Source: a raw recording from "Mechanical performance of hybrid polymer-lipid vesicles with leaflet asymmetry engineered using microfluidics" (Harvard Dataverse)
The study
The authors use microfluidics to make giant vesicles from the phospholipid DOPC and/or the synthetic block copolymer PEG-b-PLA, with matching (symmetric) or different (asymmetric) leaflets. They test membrane stretching by micropipette aspiration and lateral lipid mobility by photobleaching. Everything is cell-free; nothing shown is alive.

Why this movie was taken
It is the photobleaching (FRAP) recording of one asymmetric vesicle, with one leaflet mainly DOPC and the other mainly PEG-b-PLA; which faces outward is not stated for this file. Green is a fluorescent lipid in the membrane (inferred from the method; the dye is not named). Single view, Leica SP5 confocal. A circular spot near the centre was laser-bleached before the first frame, and there is no pre-bleach frame for comparison. There are 102 frames from a compressed video, with the bottom 40 rows cropped, 1.5 px Gaussian smoothing and one fixed contrast. Scale, frame interval and real times are unknown; across experiments bleaches lasted 1-10 s and intervals were 0.5-60 s, so no rate can be read. The focal position is not stated, and other bright objects in the field are not identified.

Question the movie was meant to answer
Does fluorescence in the bleached spot change over the recording, and if so, how and how completely?

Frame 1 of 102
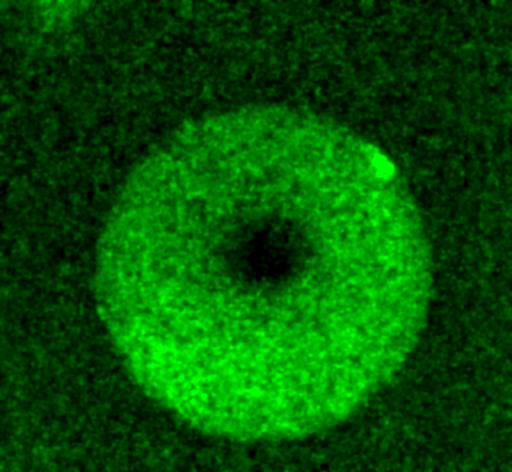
This is a cell-free giant vesicle: a closed membrane whose one leaflet is mainly the phospholipid DOPC and the other mainly the block copolymer PEG-b-PLA, with a fluorescent lipid as tracer. In a fluid leaflet, molecules constantly swap places with their neighbours by thermal motion, with no energy supply. In other work, DOPC bilayers are fluid at room temperature, whereas block-copolymer membranes are usually more viscous because their chains are longer and can entangle. Bleaching destroys dye but should leave the membrane intact, so the spot can refill only if bleached and intact tracers exchange sideways. The experiment asks whether they do, and whether some remain immobile.

The tracer now carries a steep gradient. It fills the vesicle's face as a broad disc rather than a thin ring, so the focal plane probably grazes a membrane cap. Near the centre the signal falls to about the level outside the vesicle or lower, so few intact tracers remain there. The spot's edge is graded, which could reflect the laser profile or lipids already mixing during the bleach. The surrounding membrane remains labelled, unevenly, perhaps from tilt or curvature, and forms the reservoir for any recovery. The bright deposit at the rim is unidentified, possibly a lipid aggregate.

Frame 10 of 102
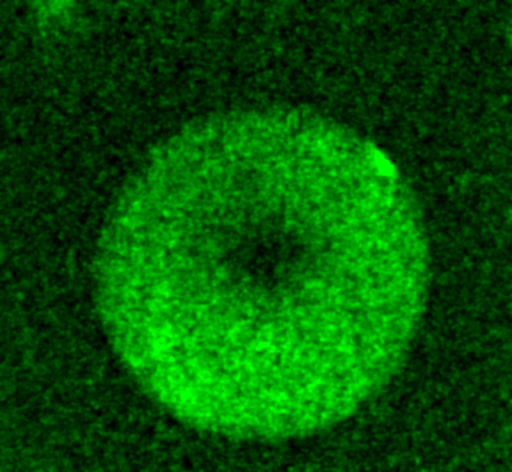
Intact tracer lipids are entering the bleached patch, so at least some of the labelled membrane is fluid. The spot's core rises gradually from near-black to a dim but measurable signal, while its boundary softens into a broad, shallow shadow that merges with the surrounding membrane. Shallowing together with blurring is what lateral diffusion predicts: random steps carry more intact dye inward than outward simply because more of it lies outside, while bleached lipids spread out the other way. Dye recovering spontaneously from a dark state would brighten the spot without widening its edge, so it fits less well, though noise leaves room for a small contribution.

The vesicle keeps its outline and the rim deposit stays put, which argues against rotation or a large focus shift bringing in fresh membrane. Refilling is still far from complete. The tracer may sit in one or both leaflets, so this does not yet show which one, DOPC or polymer, is mobile.

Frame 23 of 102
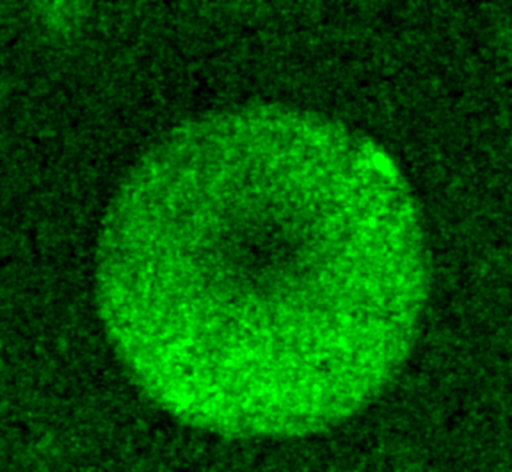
Intact tracer lipids keep diffusing into the bleached patch at a substantial, though slowing, pace. The core has gained almost as much signal again as it did up to frame 10, but over a longer stretch, and about two fifths of the original gap between it and the membrane around it has now closed. Its shadow has become wider and shallower. Some slowing is expected even if every lipid is mobile: as the gradient flattens, the net inward flux falls, and bleached lipids now spread through a larger area that must itself be refilled. A viscous polymer-rich leaflet, or a population of immobile tracer, could add to it.

A truly trapped population should leave a residual shadow fixed at the original spot size. The blurred, broadening deficit does not show one clearly, though noise could hide a minor fraction. The shadow blends into the already dimmer membrane on the side away from the brightest region, so its apparent lopsidedness probably reflects uneven starting signal rather than directed flow. Recovery remains incomplete and is still under way.

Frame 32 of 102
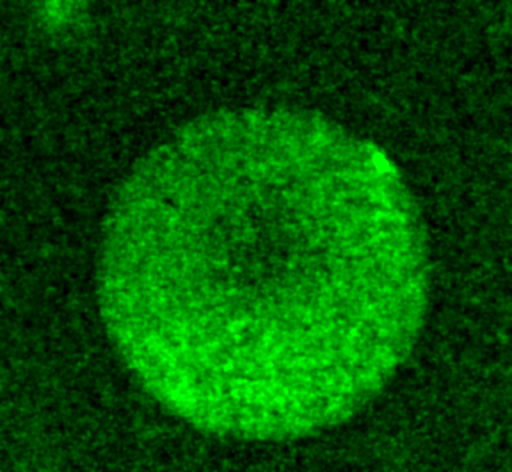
Lateral exchange is still refilling the bleached patch, more slowly than before but clearly. The core has brightened beyond the flicker, about half of the original gap between it and the membrane around it is now closed, and the darkest zone has become a faint, grainy shadow with no definable edge. The falling pace is expected as the steep gradient relaxes. The shadow stays centred on the same part of the membrane while the rim deposit holds its place, so random mixing still fits better than flow or vesicle rotation.

The vesicle is closed, so its intact tracer is a finite pool: lipids that enter the patch are lost from the surroundings, which receive bleached ones in return. The movie shows this exchange. Since frame 1 the surrounding membrane has dimmed by a few per cent, by about as much in total as the patch has gained, and the signal summed over the visible face has hardly changed. Bleaching by the imaging light alone would have lowered that sum, so it is probably slight so far. Full mixing would end in an even membrane somewhat dimmer than before the bleach. The centre remains below its surroundings, so slow diffusion and a small immobile fraction both remain possible.

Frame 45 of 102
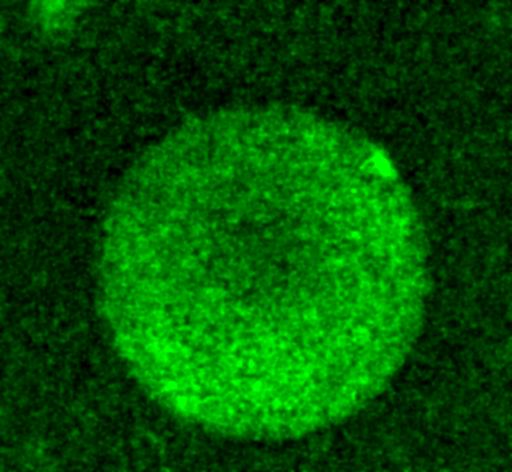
Intact and bleached tracer lipids are still mixing, at a slow but measurable pace. The centre of the patch has brightened by about as much as over the previous stretch, although that stretch was shorter; single frames hide the gain because signal flickers by a good part of it between neighbours. About three fifths of the original gap to the surrounding membrane has closed. What remains is a broad, shallow deficit, still centred on the same part of the membrane and without a sharp edge.

A long tail like this is built into diffusion on a surface. Once the deficit has spread well beyond the original spot, its depth at the centre falls roughly in inverse proportion to elapsed time, so each further gain takes longer. A second explanation also fits: if tracer sits in both leaflets, lipids in the DOPC leaflet may have mixed already while those among the PEG-b-PLA chains lag behind. Lipids rarely flip between leaflets (with a half-time of about 7.5 h in a vesicle of POPC and another copolymer [PMC5770682]), so the two pools could recover separately. This single averaged signal cannot separate these cases, and no plateau has been reached.

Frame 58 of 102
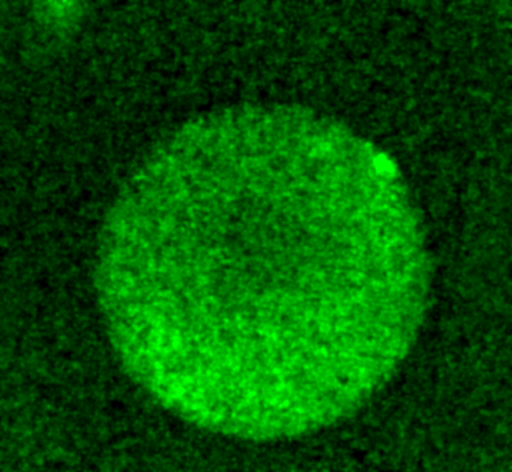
Tracer lipids continue to exchange slowly across the patch. The centre is still dimmer than the membrane around it and flickers, but averaged over several frames it has risen again, and about two thirds of the original gap to its surroundings has now closed. The shallow shadow neither sharpens nor moves. This gradual, ever slower gain fits the tail of diffusion, though a smaller, slower pool of tracer would look similar. The grain changes from frame to frame, so it gives no evidence of lasting lipid-rich or polymer-rich domains at this resolution.

The broad difference between the vesicle's brighter and dimmer sides also persists. Diffusion would take longer to even out tracer across the whole face than across the spot, but tilt, focus or illumination probably contributes. Some of the remaining central dimness could likewise come from a curved cap lying slightly out of focus at its middle. With no pre-bleach frame, the residual shadow cannot all be counted as unrecovered or immobile lipid.

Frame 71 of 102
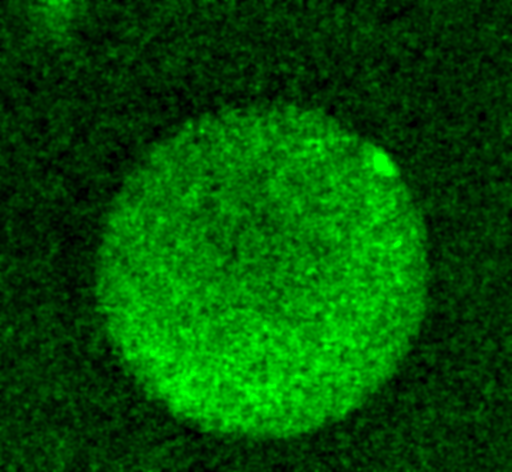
The tracer lipids are still redistributing, very slowly. The patch centre gains about as much over this stretch as over the last one once flicker is averaged out, while the surrounding membrane does not brighten, so the gain is local; nearly three quarters of the original gap has closed. The centre stays slightly dimmer than the membrane around it, and the shadow grades into its surroundings without an edge. Individual lipids in the fluid fraction presumably keep swapping places as fast as before, but as intact and bleached tracers become evenly mixed, fewer of those swaps change the signal. A slow image therefore does not mean a stiffening membrane. The slow diffusive tail and a small immobile fraction remain equally open.

The membrane itself also appears to have come through the bleach intact. Intense illumination of dyes can oxidise unsaturated lipids such as DOPC, and in other vesicles this has caused extra membrane area, shape fluctuations or pores [PMC5096028]. Here the vesicle keeps its round outline and size, and the small dark specks near the centre come and go between frames, so they are probably noise rather than lasting holes. Subtler damage would not show at this resolution.

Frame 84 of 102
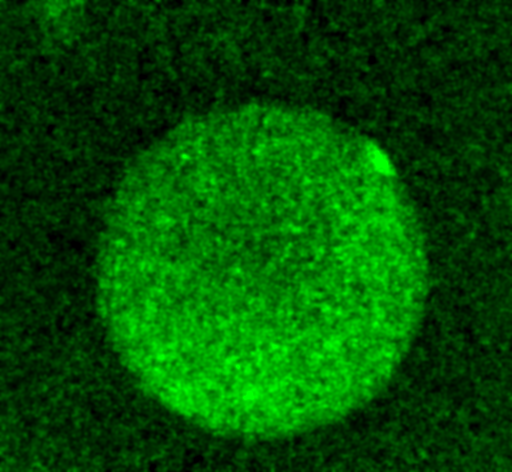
Any further gain of tracer in the patch is now small enough to hide in the flicker over this stretch alone. The patch centre stays slightly dimmer than the membrane beside it, and its darkest grains shift from frame to frame. A rise as slow as the diffusive tail should now give would look much like this, so the stretch does not by itself show that recovery has stopped. Neither the patch nor the surrounding membrane clearly dims, so bleaching by the imaging light is probably slight here, although a slow loss could still cancel part of an equally slow gain from diffusion.

The rim deposit is also informative. It stays at the same place on the vesicle's edge, with no halo of brighter membrane growing around it. Its brightest area is about a quarter smaller than at the start, which could be bleaching, a slight focus change or slow loss of dye. If it is a lipid aggregate, it is therefore not visibly feeding labelled lipid into the membrane, and the earlier refilling more likely drew on the surrounding membrane. A small tracer exchange could go unseen, because lipids entering a fluid leaflet would soon be diluted.

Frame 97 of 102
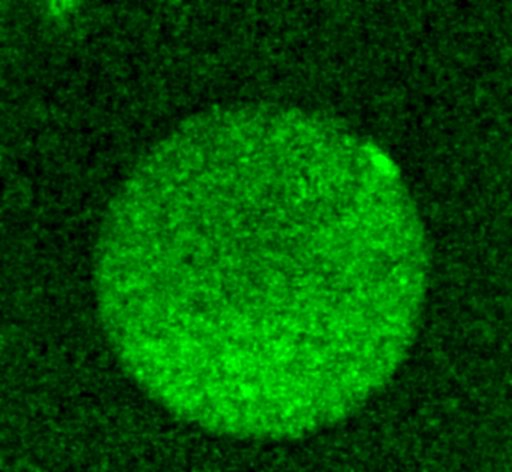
The tracer lipids are still creeping toward even mixing. Within this stretch the gain cannot be told from flicker, but since frame 58 the patch centre has risen by about a tenth of the original gap, while equally small areas of the surrounding membrane have not. The centre stays slightly dimmer than the membrane toward the vesicle's brighter side. The remaining dimness merges with the generally dimmer membrane on the opposite side, so little of it can be assigned to the bleach alone.

The state reached limits what could be immobile. The spot began almost empty of signal. If DOPC and polymer leaflets carried similar amounts of tracer and one were frozen, the centre should have stalled near half its surroundings, with its original boundary. It is now at roughly three quarters of the average around it, still above half of even the brighter side, and its boundary has spread. Most tracer is therefore probably mobile, either because both leaflets are fluid or because the dye sits mainly in one fluid leaflet. A trapped minority is not excluded, because the spot's edge was graded from the start and such tracer could leave a similarly soft shadow. Recovery is substantial, but its completeness remains unproven without a pre-bleach reference.

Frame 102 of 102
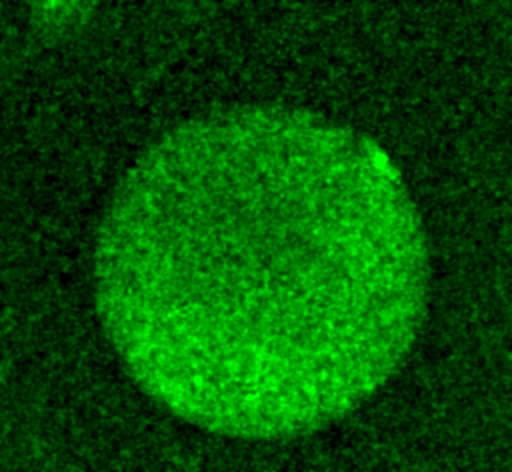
The tracer lipids finish the recording without a change that can be told from flicker over these last few frames: the patch centre stays somewhat dimmer than the membrane toward the brighter side. The vesicle keeps its outline.

Across the movie, an almost empty spot refilled at a steadily falling pace while its deficit spread and blurred and the surrounding membrane dimmed slightly. About four fifths of the original gap between the centre and the membrane around it has closed. Lateral diffusion of tracer in a fluid membrane explains this best, so pairing a polymer leaflet with a DOPC leaflet did not freeze the labelled lipid as a whole. In an asymmetric vesicle of POPC and another copolymer, tracer in the lipid leaflet moved at a speed between those of the pure lipid and pure polymer membranes, suggesting that the polymer chains slow the lipids they meet [PMC5770682]. Something similar may happen here, but this movie cannot test it.

The late curve fits both a diffusive tail still rising and an approach to a plateau. A trapped minority also remains possible, so recovery is substantial but not shown to be complete, and the movie cannot say how fast each leaflet mixes.

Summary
This cell-free vesicle pairs a mainly DOPC leaflet with a mainly PEG-b-PLA leaflet. Thermal motion makes molecules in a fluid leaflet change places, so intact fluorescent tracer can replace bleached tracer without an energy supply. At frame 1 the bleached patch was almost empty of signal, with a steep but already graded edge. By frames 10-23 intact tracer had entered from the surrounding membrane, and the deficit had become shallower and broader, as lateral diffusion predicts; about two fifths of the gap between the core and its surroundings had closed by frame 23. Refilling slowed but continued: about half the gap was closed by frame 32, two thirds by frame 58 and four fifths by the end. From frame 71 onward each short stretch was hard to tell from flicker, yet the centre still rose across frames 58-102 taken together, leaving a faint, edgeless dimness. Up to about frame 58 the surrounding visible membrane lost about as much signal as the patch gained. The vesicle kept its outline and the rim deposit stayed in place, so rotation or a large focus shift is unlikely to explain the refilling. The tracer was therefore largely mobile, although its leaflet is unknown. Frame numbers give order only; real times are unknown.

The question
The movie answers this partly. Fluorescence in the bleached spot clearly does recover: compare the near-black core at frame 1 with the dim, blurred patch at frame 23 and the faint shadow at frame 58. The gain slowed steadily, the deficit widened as it faded, and the surroundings dimmed while the visible total stayed nearly constant, which supports lateral diffusion over dye recovering in place. By frames 97-102 the centre had reached roughly three quarters of the average signal around it, measured above the level outside the vesicle. Completeness cannot be settled without a pre-bleach image: the membrane is uneven, the late curve fits a slow diffusive tail and a plateau equally well, and an immobile minority or focus could leave the remaining dimness. No rate in real time can be read.

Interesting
1. The brighter side of the vesicle stays brighter from frame 1 to frame 102, although tracer crosses the patch, and the difference narrows only slightly near the end. Tilt or illumination is the likeliest cause; a lasting difference in membrane composition is possible, and the late narrowing could be slow evening-out of tracer or a slight drift. I am confident of the pattern, not its cause. A z-stack, a rotated sample and a second, leaflet-specific dye would test it.

2. The patch core at frame 1 is clearly darker than the surrounding medium. The haze outside may be out-of-focus light, or tracer in small vesicles or micelles that could resupply the membrane. Outside supply is speculative: the widening deficit and the matching loss from the surrounding membrane favour lateral supply. Washing the vesicles, or bleaching a whole one, would test for it.

3. The rim deposit persists without a growing bright halo, but its brightest area shrinks by about a third over the movie, proportionally more than the membrane around it dims. It may be a lipid-polymer aggregate left from assembly whose dye bleaches slowly because it exchanges little with the membrane; a small focus change or slow release of dye could look the same. I am fairly sure it persists and fades, but unsure of its identity or attachment. Bleaching the deposit alone and imaging separately labelled polymer would test this.

